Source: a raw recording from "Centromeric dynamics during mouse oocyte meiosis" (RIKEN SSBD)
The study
The collection holds confocal time-lapses on SUMO, PIAS ligases, Sgo2 and PP2A at centromeres, and on centromeric cohesion, in mouse oocytes. Other movies show CENP-C alone, PIAS1 fused to CENP-C, or dominant-negative PIAS1 (C350S) with or without CENP-C.

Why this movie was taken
It is one of several recordings of an oocyte expressing mNeonGreen-CENP-C without PIAS1. It may be a comparison for the PIAS1 fusions, but the record does not say so. Green is mNeonGreen-CENP-C, a centromere protein; magenta is H2B-mCherry (chromosomes). One fluorescence panel: a maximum projection of 10 planes 2.7 µm apart, so depth is lost and objects may overlap. 0.068 µm per pixel, field 30 µm. 44 frames about 20.1 min apart, 0 to 862.5 min from the first frame, whose meiotic stage is not recorded; 21 frames are missing and black. Jumps of the whole field are probably re-centring. Smoothed, gamma 0.8, one fixed contrast per channel; bleaching is uncorrected. No drug or stimulus is stated.

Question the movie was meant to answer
Not stated; probably, where is the CENP-C signal, and how do it and the chromosomes behave over time in meiosis?

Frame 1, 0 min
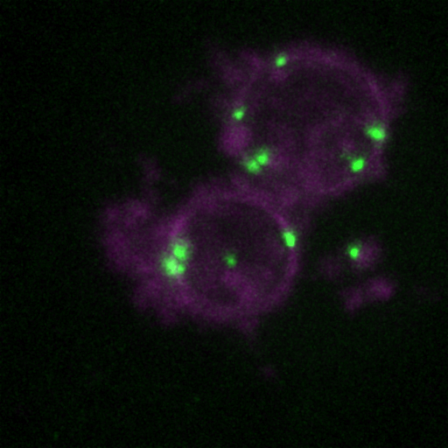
This is a mouse oocyte, probably still in prophase I arrest with an intact germinal vesicle. Its chromatin is decondensed and wraps two large, round bodies about 8-10 µm across: H2B-mCherry outlines their rims and leaves much of their interiors dim. These are most likely two nucleoli in one nucleus, the "surrounded nucleolus" arrangement typical of full-grown, transcriptionally quiet oocytes, though neither nucleoli nor nuclear envelope is labelled.

CENP-C binds centromeric chromatin and helps build the kinetochore, which captures spindle microtubules. A mouse oocyte has 20 bivalents, so 40 sister-centromere pairs, yet CENP-C forms only about a dozen foci, most along the nucleolar rims and one on a separate chromatin patch. Several centromeres must therefore share a focus, aided by projection overlap. In mouse nuclei, pericentromeric heterochromatin commonly gathers into such chromocentres beside nucleoli.

When meiosis resumes, the envelope normally breaks down, chromosomes condense and a spindle assembles; homologues separate at anaphase I, while protected centromeric cohesion holds sisters together until anaphase II. The movie can test whether CENP-C stays on centromeres through these steps, and how chromosomes behave without a PIAS1 fusion. Nothing yet shows that this oocyte has resumed meiosis.

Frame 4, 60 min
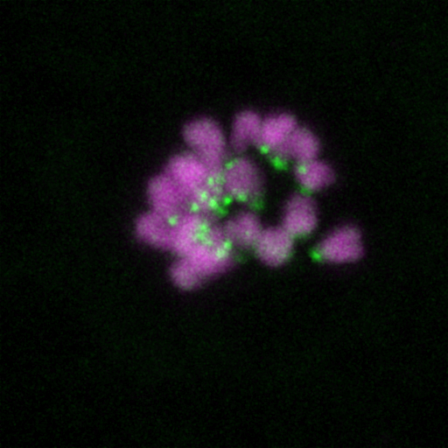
The oocyte has resumed meiosis, and its decondensed chromatin has become compact, separate chromosomes, probably bivalents. By 20 min the chromatin rims had tightened around much smaller nucleolar bodies and chromatin threads extended beyond them. By 60 min both bodies are gone and H2B-mCherry fills thick, rounded chromosomes, brighter because the histones are packed more densely. Rising CDK1 activity probably drives condensation, nucleolar disassembly and envelope breakdown, although the envelope itself is unlabelled.

CENP-C's large, bright clusters have given way to more numerous, smaller foci, so the shared chromocentres are probably dispersing into individual centromeres. CENP-C is not confined to them: mNeonGreen also coats the whole chromosomes evenly, about twice as strong relative to H2B as at 0 min. Excess tagged protein may be binding chromatin generally. Most foci face the interior of a partly open ring about 13 µm across, with arms outward; one outlying chromosome also points its CENP-C end inward. This fits early prometaphase, when mouse oocyte chromosomes surround a forming microtubule mass, but former nucleolar clustering could also leave centromeres inside. Nothing yet shows bi-orientation.

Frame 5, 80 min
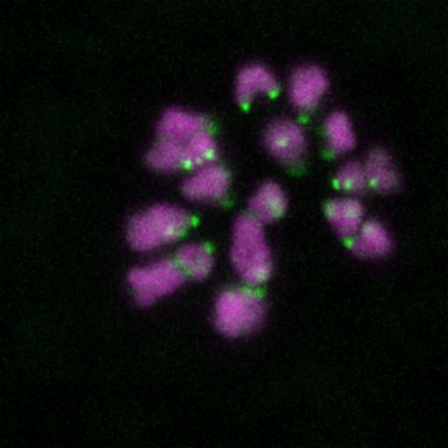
The bivalents have individualised and moved apart, which fits the oocyte being in early prometaphase I. The crowded chromosomes have resolved into about 17 distinct bodies, some still touching or overlapping in projection, and the whole group has widened from roughly 15 × 12 µm to 18 × 19 µm. The tight cluster of CENP-C foci has broken up as each centromere travels with its own chromosome.

One chromosome is horseshoe-shaped with CENP-C at both tips. Mouse centromeres lie at chromosome ends, so this is most likely a bivalent: two homologues joined through their arms by a chiasma. Both its centromeres face the group's interior, so it is not visibly stretched between opposite poles.

Many other foci also face inward. In mouse oocytes, a growing microtubule ball and motors acting on chromosome arms move chromosomes to its surface; that probably drives this spreading, but tubulin is unlabelled. The few central bodies could lie above or below that ball. No metaphase plate has formed.

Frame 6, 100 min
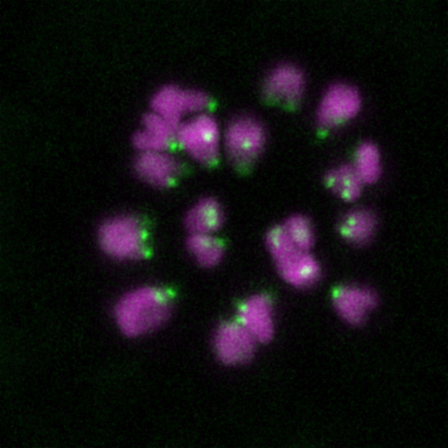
The bivalents have settled further into a hollow arrangement with their centromeres inward, so the oocyte is still in early prometaphase I. The group has grown only slightly, from about 18 × 19 to 19 × 20 µm, but chromosomes are more evenly spaced around it, with a clearer middle. Spreading has probably slowed as chromosomes reach the surface of the presumed microtubule ball. Two small groups still lie over the interior; the projection cannot say whether they sit inside the ball or above or below it.

CENP-C foci now often appear as pairs, about 1 µm apart, on the inner face of one chromosome. These may be the two homologues' centromeres, each with its sisters unresolved, though some could be sisters. If they are homologues, both face the same way, and the bivalent is not yet stretched between opposite poles. The horseshoe is no longer recognisable; a rounded body nearby, with two inward foci, may be the same bivalent turned. No plate or spindle axis has appeared.

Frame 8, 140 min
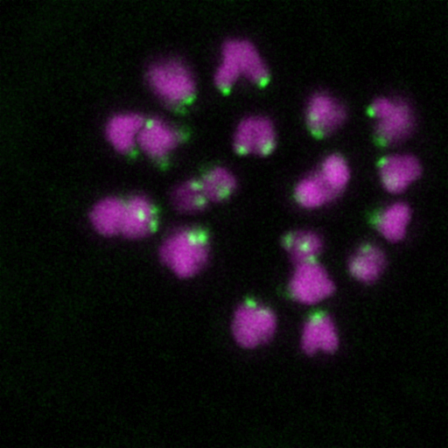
The bivalents have finished separating from one another and still point their centromeres inward, so the oocyte remains in prometaphase I. The crowded cluster of chromosomes on one side of the ring has dispersed, and about 20 bodies can now be counted, matching the 20 bivalents expected. The group has widened only modestly, to about 22 × 21 µm, so the main change is redistribution, probably around the surface of the presumed microtubule ball.

One bivalent is now clearly V-shaped, with a CENP-C focus at each tip about 2.6 µm apart; a neighbour carries two foci about 1.7 µm apart. Such wide spacing is best explained by homologous centromeres on a bivalent joined through its arms, each focus holding unresolved sisters. Some closer pairs, under 1 µm apart, remain ambiguous. In both bivalents the two centromeres face the interior, so they show no stretching between opposite poles. No plate or spindle axis is visible.

The CENP-C coat along the arms has faded to about half its 60-min strength relative to H2B, while foci stay bright at the centromeric ends. Tagged CENP-C is therefore becoming more selective for centromeres, perhaps as CDK1 activity rises.

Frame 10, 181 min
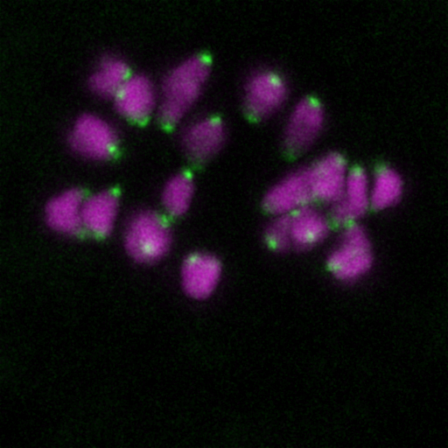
The bivalents have begun to stretch along a shared axis, the first sign here of a bipolar spindle. At least six are now oblong, with CENP-C at opposite ends about 3-5 µm apart, and five of these axes lie within roughly 10° of one another. At 140 min, resolved pairs mostly faced the interior from one side. Presumably microtubules are now pulling homologous centromeres toward opposite poles while chiasmata and arm cohesion hold the homologues together; H2B-mCherry stays continuous between the foci, so this is not anaphase.

The group has also narrowed along roughly that axis, from about 22 × 21 to 24 × 17 µm, leaving an open middle. This resembles the prometaphase belt described in mouse oocytes, where chromosomes ring an elongating spindle before forming a plate.

Bi-orientation looks incomplete: several bivalents remain compact, with CENP-C resolved at only one end, although some may be viewed end-on. Stretching also cannot show whether attachments are stable or end-on.

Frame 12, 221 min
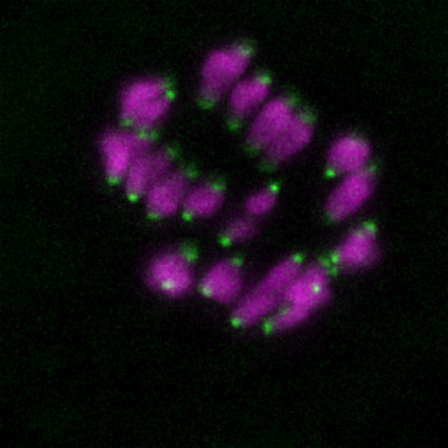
Most bivalents now appear bi-oriented in late prometaphase I. At 181 min at least six had CENP-C at opposite ends along a shared axis; now at least ten do, including compact ones, with foci about 2.5-6 µm apart. Opposing microtubule pull has probably spread to bivalents that lacked it, although some may simply have turned into view. The common axis has rotated by roughly 15°, so the presumed spindle, or the whole oocyte, has turned.

One bivalent near the middle shows the tension well: two H2B-mCherry lobes, CENP-C at their outer ends 4.8 µm apart, meet at a thin, faint waist. This is probably a chiasma near the non-centromeric ends; homologues that have already parted cannot be ruled out. The others remain continuous, so this is not anaphase.

The bivalents still ring an open middle, about 21 µm across and 16 µm along the axis. Orientation has therefore advanced before congression: no compact plate has formed, though an oblique view could exaggerate the ring's depth along the axis.

The CENP-C coat on the arms is now nearly gone, about a quarter of its 60-min strength, leaving almost all clear signal at the centromeres.

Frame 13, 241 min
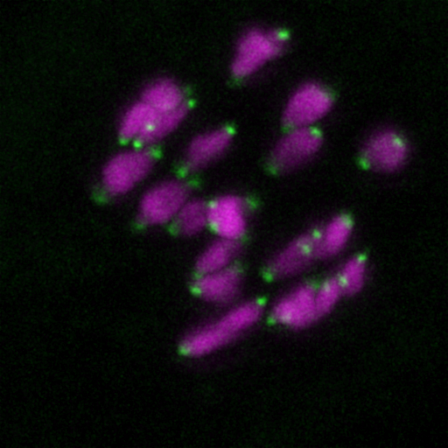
Bi-orientation holds and probably extends to more bivalents, but congression has not followed, so the oocyte is still in late prometaphase I. About a dozen bivalents now carry CENP-C at opposite ends, roughly 2.5-6 µm apart. Their axes are mostly within 10° of one another and have turned together by a further 10° or so, as expected if the presumed spindle or whole oocyte is rotating.

The bivalents are strewn more widely along this axis, over about 20 µm against 16 µm before, and the ring has become irregular. They may be moving along the spindle between unequal pulls, or a belt may be tilting in view; the projection cannot separate these.

The longest bivalent spans 6.2 µm with H2B-mCherry continuous, so chiasmata and arm cohesion still appear to resist the pull. The thin-waisted bivalent cannot be traced with confidence, but no clearly separated homologues are visible, which weakens the idea that it had parted. Many chromosomes have moved too far to follow individually.

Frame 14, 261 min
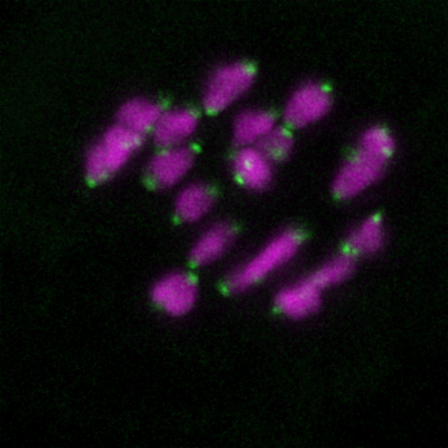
The oocyte remains in late prometaphase I: bi-orientation holds, but the bivalents show no net congression. About a dozen still carry CENP-C at opposite ends, roughly 3-6 µm apart. The group still spans about 20 µm both along their shared axis and across it. That axis has barely turned, so the rotation seen since 181 min has slowed or paused.

Within this steady outline, bivalents have changed neighbours, too far to follow most individually. They are probably still sliding along or around the spindle as microtubule forces on the two homologues change. Known work in mouse oocytes describes a long prometaphase I with many lateral or corrected attachments before stable end-on fibres form; these frames cannot show attachment type.

One long bivalent spans 6.2 µm with continuous H2B-mCherry, so homologues remain linked. A bright compact body has two CENP-C foci about 1.1 µm apart toward one side; it may lack bi-orientation, or be overlapping bivalents.

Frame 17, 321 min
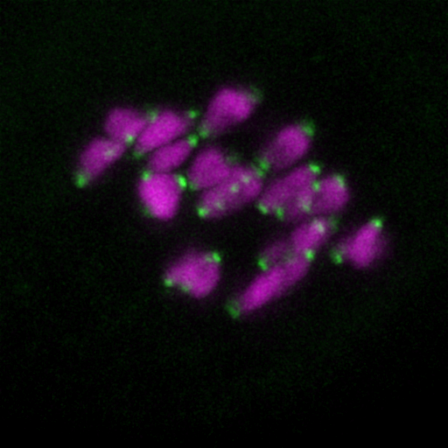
The bivalents have begun to congress, bringing the oocyte closer to metaphase I. Over the unimaged hour the group shortened along the shared bivalent axis from about 20 to 15 µm, and its centres now lie within roughly 11 µm of one another along it, instead of 17. Across the axis it still spans about 19 µm, so the chromosomes have not simply clustered in all directions. Opposing pulls on homologous centromeres, plus motors pushing on arms, have probably drawn outlying bivalents toward the spindle equator. A tilted belt turning edge-on could also explain part of this narrowing.

The shared axis has barely turned. At least ten bivalents still seem to carry CENP-C at opposite ends, about 3-5 µm apart, without visibly separated homologues. One bright, compact body now has foci at opposite ends about 3 µm apart, but it cannot be identified confidently as the doubtful one at 261 min.

The band remains staggered and partly open, so alignment is incomplete and anaphase has not begun.

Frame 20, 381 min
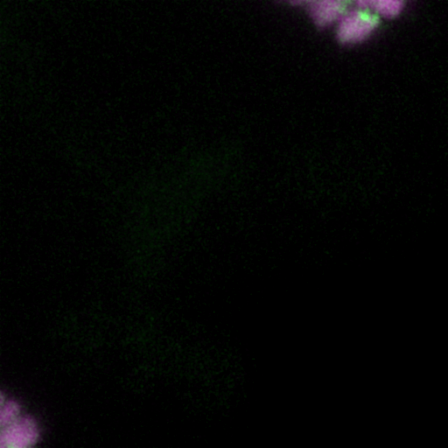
The oocyte has most likely passed through anaphase I during the unimaged hour and is now in telophase I. Its single band of bivalents has been replaced by two chromatin masses, both cut off at the field edges, with at least 32 µm between them. Separase, freed when APC/C became active, probably cleaved arm cohesin, letting homologues part before the spindle elongated.

In the better-seen mass, CENP-C is concentrated away from the other mass and lobes of H2B-mCherry trail toward it, as expected when centromeres lead. The foci are too crowded to show whether sisters remain paired. mNeonGreen also coats the chromatin of both masses, about five times more strongly relative to H2B than at 321 min. Overlap alone would raise both signals, so tagged CENP-C has probably bound back along the chromosomes, perhaps as CDK1 activity fell.

A faint mNeonGreen streak about 11 µm long lies along the line joining the masses, probably marking the midzone. The dark, presumably extracellular space indents beside it, suggesting a cleavage furrow and polar body extrusion, though neither membrane nor tubulin is labelled.

Full metaphase alignment was not seen, and both sets are only partly in view, so accurate segregation cannot be judged.

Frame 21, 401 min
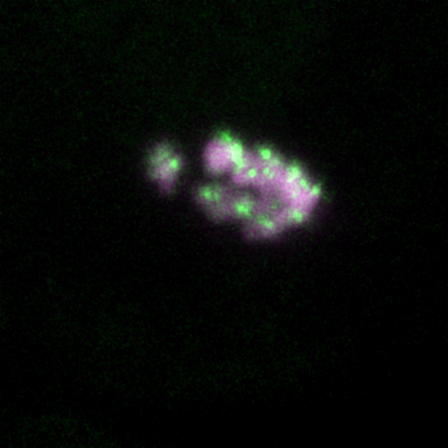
One segregated chromosome set, presumably one of the two masses from 381 min brought into view by re-centring, stays condensed and clumped in telophase I or early meiosis II. H2B-mCherry forms a lumpy, partly open loop about 8 × 7 µm, with no sign of swelling into an interphase nucleus. Mouse oocytes normally enter meiosis II without replicating DNA or rebuilding a full nucleus, though live imaging describes a brief, partly decondensed interkinesis (PMC6680117).

Tagged CENP-C now coats the whole set, at least eight times more strongly relative to H2B than at 321 min, and about 14 foci stand out above this coat. It resembles the coat on the newly condensed chromosomes at 60 min; low CDK1 activity is a possible common cause, but is not reported here. Many foci lie along one outer edge, fitting centromeres that led toward a pole. Two close pairs, about 0.4 and 0.7 µm apart, could be sister centromeres held by protected cohesion, or overlapping neighbours. The 20 chromosomes expected cannot be counted.

A separate body, about 2 × 3.5 µm with one bright CENP-C focus, lies roughly 1.5 µm away. It holds about 8% of the visible H2B signal, so it is probably one or two chromosomes that lagged or drifted from the group. The other set is out of view, so oocyte and polar body cannot be told apart, nor mis-segregation inferred.

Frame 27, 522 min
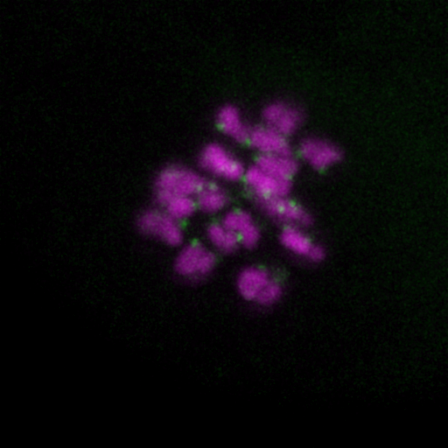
The segregated set has loosened into individual chromosomes, most likely univalents in prometaphase II. Over the unimaged two hours, the lumpy 8 × 7 µm loop has become a scattered group about 14 µm wide, with roughly 17 bodies resolved, close to the 20 expected after meiosis I. They remain condensed, though a brief, partly decondensed interkinesis, as described in mouse oocytes (PMC6680117), could have passed unimaged. Microtubules and arm-pushing motors are probably spreading them, but no plate has formed.

Several bodies are two-lobed, as expected once arm cohesin has gone and sisters are held mainly near their centromeres. Some CENP-C pairs are about 0.8-0.9 µm apart, others about 2 µm; these could be sister centromeres or neighbours, so cohesion cannot be judged.

The CENP-C coat has largely left the arms, falling about sixfold relative to H2B since 401 min, probably as CDK1 activity recovers. Small, often inward-facing foci remain, about half as bright as those at 321 or 401 min. Sister centromeres that have moved apart would each carry about half the signal of a shared focus, but real loss could contribute. This may also be the other set: oocyte and polar body remain indistinguishable, and the separate body cannot be traced.

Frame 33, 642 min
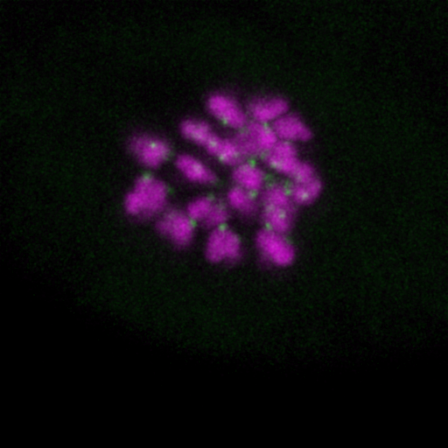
The oocyte is still in meiosis II, and its chromosomes probably form a loose ring or plate that turns in view. At 582 min the scattered group had become a band about 13 µm long and 7-8 µm wide, plus one body just outside it; now it is an open rosette about 13 × 12 µm. A disc of that diameter seen first edge-on, then nearly face-on, fits both sizes, so the scatter at 522 min may partly have been viewing angle. A brief congression that then failed remains possible.

Centromeres still tend to face the interior, with arms outward. One peripheral chromosome is heart-shaped, its two lobes joined beside a single CENP-C focus, as expected if protected cohesion holds sister centromeres after arm cohesion has gone. About 18-20 bodies form one group, so anaphase II has not begun.

The broad cytoplasmic haze beside one curved edge favours the oocyte over the polar body.

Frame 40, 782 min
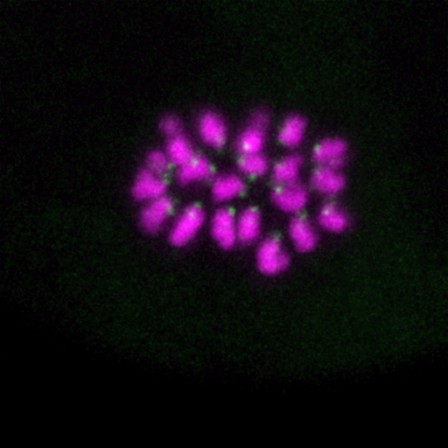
The oocyte remains in meiosis II with its chromosomes still condensed, and they have moved apart enough to read as separate bodies. By 722 min the crowded rosette had opened; since then the chromosomes have shifted places within a group now about 15 × 11 µm. About 20 bodies can be counted, matching the univalents expected after meiosis I. This argues against widespread sister separation, though overlap could hide errors in either direction.

Most chromosomes are short rods with CENP-C at the inner end and arms radiating outward. This fits a metaphase II plate viewed near a pole: sister centromeres facing opposite poles would overlap along the line of sight, while arms extend beyond the spindle. A prometaphase ball remains possible, since no edge-on view has recurred to support the turning plate proposed at 642 min. Two parallel rods with foci about 1.6 µm apart could be neighbours or separated sisters.

Unfertilised mouse oocytes normally arrest at metaphase II, with APC/C inhibited by Emi2; the absence of anaphase fits this.

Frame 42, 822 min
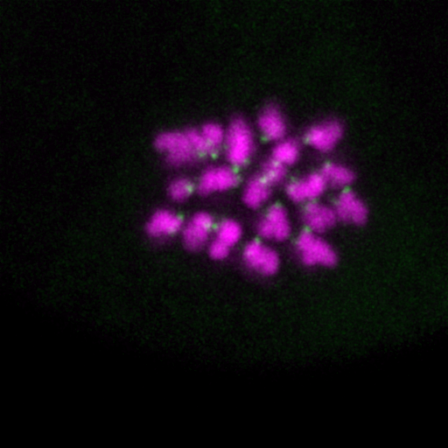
The oocyte stays in meiosis II with no sign of anaphase, but its chromosomes are still moving. Their group holds at about 15 × 12 µm with 18-20 bodies, yet within 40 minutes many have turned or changed neighbours, and the arms no longer radiate as evenly. Since 802 min much of the change resembles the whole group turning by roughly 15-20°, with smaller local shifts on top. Attachments being lost and remade could add to this, but settled metaphase II chromosomes in mouse eggs still drift at about 0.1 µm per minute (PMC6680117), enough for some of this shuffling. The movement therefore does not exclude a metaphase II plate.

Two central chromosomes already had their CENP-C ends close together; they now lie end to end, about 5 µm long, with three foci near their junction. As both were already full-sized bodies, they are probably neighbours, not sisters separating. A triangular chromosome keeps a focus at its apex, as expected if its sisters remain joined near the centromere. Some chromosomes show two foci about 1 µm apart, possibly sister centromeres seen from the side.

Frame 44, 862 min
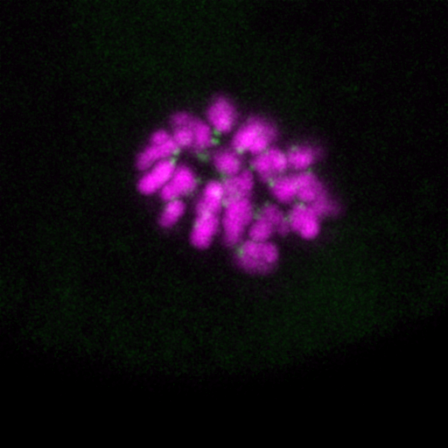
The oocyte ends the recording still in meiosis II, with its chromosomes condensed, mobile and held in one group, so anaphase II has not begun. At 842 min the chromosomes formed a rounder, more radial rosette, but by 862 min they had shifted again and overlapped more, within about 14 × 12 µm. The group again seems to have turned by about 10° between images, so a spindle rotating or tilting in view could explain part of this; slow drift on a settled spindle or attachments being remade could explain the rest.

The outermost chromosome kept one CENP-C focus at its inner end through 842 min; two foci about 0.6 µm apart now lie there. They could be its sister centromeres seen from a new angle, or one could belong to a neighbour. Two parallel bodies about 4.5-5 µm long are probably overlapping chromosomes.

CENP-C foci remain at chromosome ends, and no widespread sister separation is visible roughly eight hours after anaphase I. This suits metaphase II arrest, but an edge-on view that could confirm a settled metaphase plate was not obtained here.

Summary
CENP-C marks the centromeres, where kinetochores form and microtubules pull; cohesion resists that pull until it is cut. At 0 min the oocyte was probably in prophase I arrest, with centromeres clustered beside two presumed nucleoli. By 60 min chromatin had condensed and these bodies had gone. Bivalents then spread into a hollow group with centromeres inward, about 20 being countable at 140 min.

From 181 min, homologous centromeres were increasingly drawn to opposite ends along a shared axis, presumably by a bipolar spindle. The bivalents stayed scattered until about 261 min and were partly gathered at 321 min. Anaphase I fell in the gap before 381 min, when two chromatin masses and a probable midzone were seen.

One set stayed condensed and had loosened by 522 min into probable univalents. These kept shifting and turning within one group until 862 min, without anaphase II. That fits the usual metaphase II arrest, but the viewing angle left a settled plate unconfirmed.

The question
The movie answers this partly. CENP-C foci stay at centromeres throughout: in shared clusters (0 min), at chromosome ends facing inward (140 min), at opposite ends of stretched bivalents (261 min), and as fainter, mostly inward foci in meiosis II (522 and 862 min). The tagged protein is not only there. It also coats whole chromosomes just after condensation (60 min), fades from the arms by 221 min, returns strongly in telophase I (381-401 min) and has mostly gone by 522 min.

The chromosomes resume meiosis, bi-orient, segregate once and stay condensed, so this oocyte completes meiosis I without a PIAS1 fusion. That outcome is not uniform: of three other oocytes with the same tag, one divided, while two still held bivalents when their recordings ended at about 820 and 870 min. Missing frames hide full alignment and anaphase I, and segregation accuracy and sister cohesion cannot be judged. These oocytes alone cannot show what PIAS1 changes.

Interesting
1. Anaphase I came within an hour of visibly incomplete alignment (321 min), roughly 4.5-6 hours after condensation. Another study found about 8 hours from envelope breakdown to polar body extrusion, with misaligned bivalents still common at 5.5 hours (PMC6416240). The checkpoint may have been satisfied early here. Tagged CENP-C does not hasten division in every oocyte, since two with the same tag had not divided more than 10 hours after condensing. Confidence is low because frames are missing. Test: image uninjected and CENP-C-dose-matched siblings every few minutes with a Mad2 reporter.

2. A body with one CENP-C focus, holding about 8% of the visible H2B, lay about 1.5 µm from the segregated set at 401 min. It could be one or two lagging chromosomes, or ones merely drifting in telophase. Its separation in projection is clear, but its meaning is uncertain. Test: track kinetochores in 3D through anaphase, then count chromosomes in metaphase II spreads.

3. The CENP-C coat changes about eightfold while H2B stays similar, and recurs in another dividing oocyte with this tag. Its timing suggests that high CDK1 activity keeps tagged CENP-C off the arms; overexpression may exaggerate it. Test: inhibit CDK1 in metaphase I with separase blocked, and stain endogenous CENP-C at matched stages.

4. CENP-C foci were about half as bright after anaphase I as before it. The other dividing oocyte also dimmed, but an undivided one kept bright foci to about 820 min, so bleaching alone is unlikely. Sister centromeres resolving into separate foci may explain it; real loss is possible. Test: sum the CENP-C per chromosome in 3D.

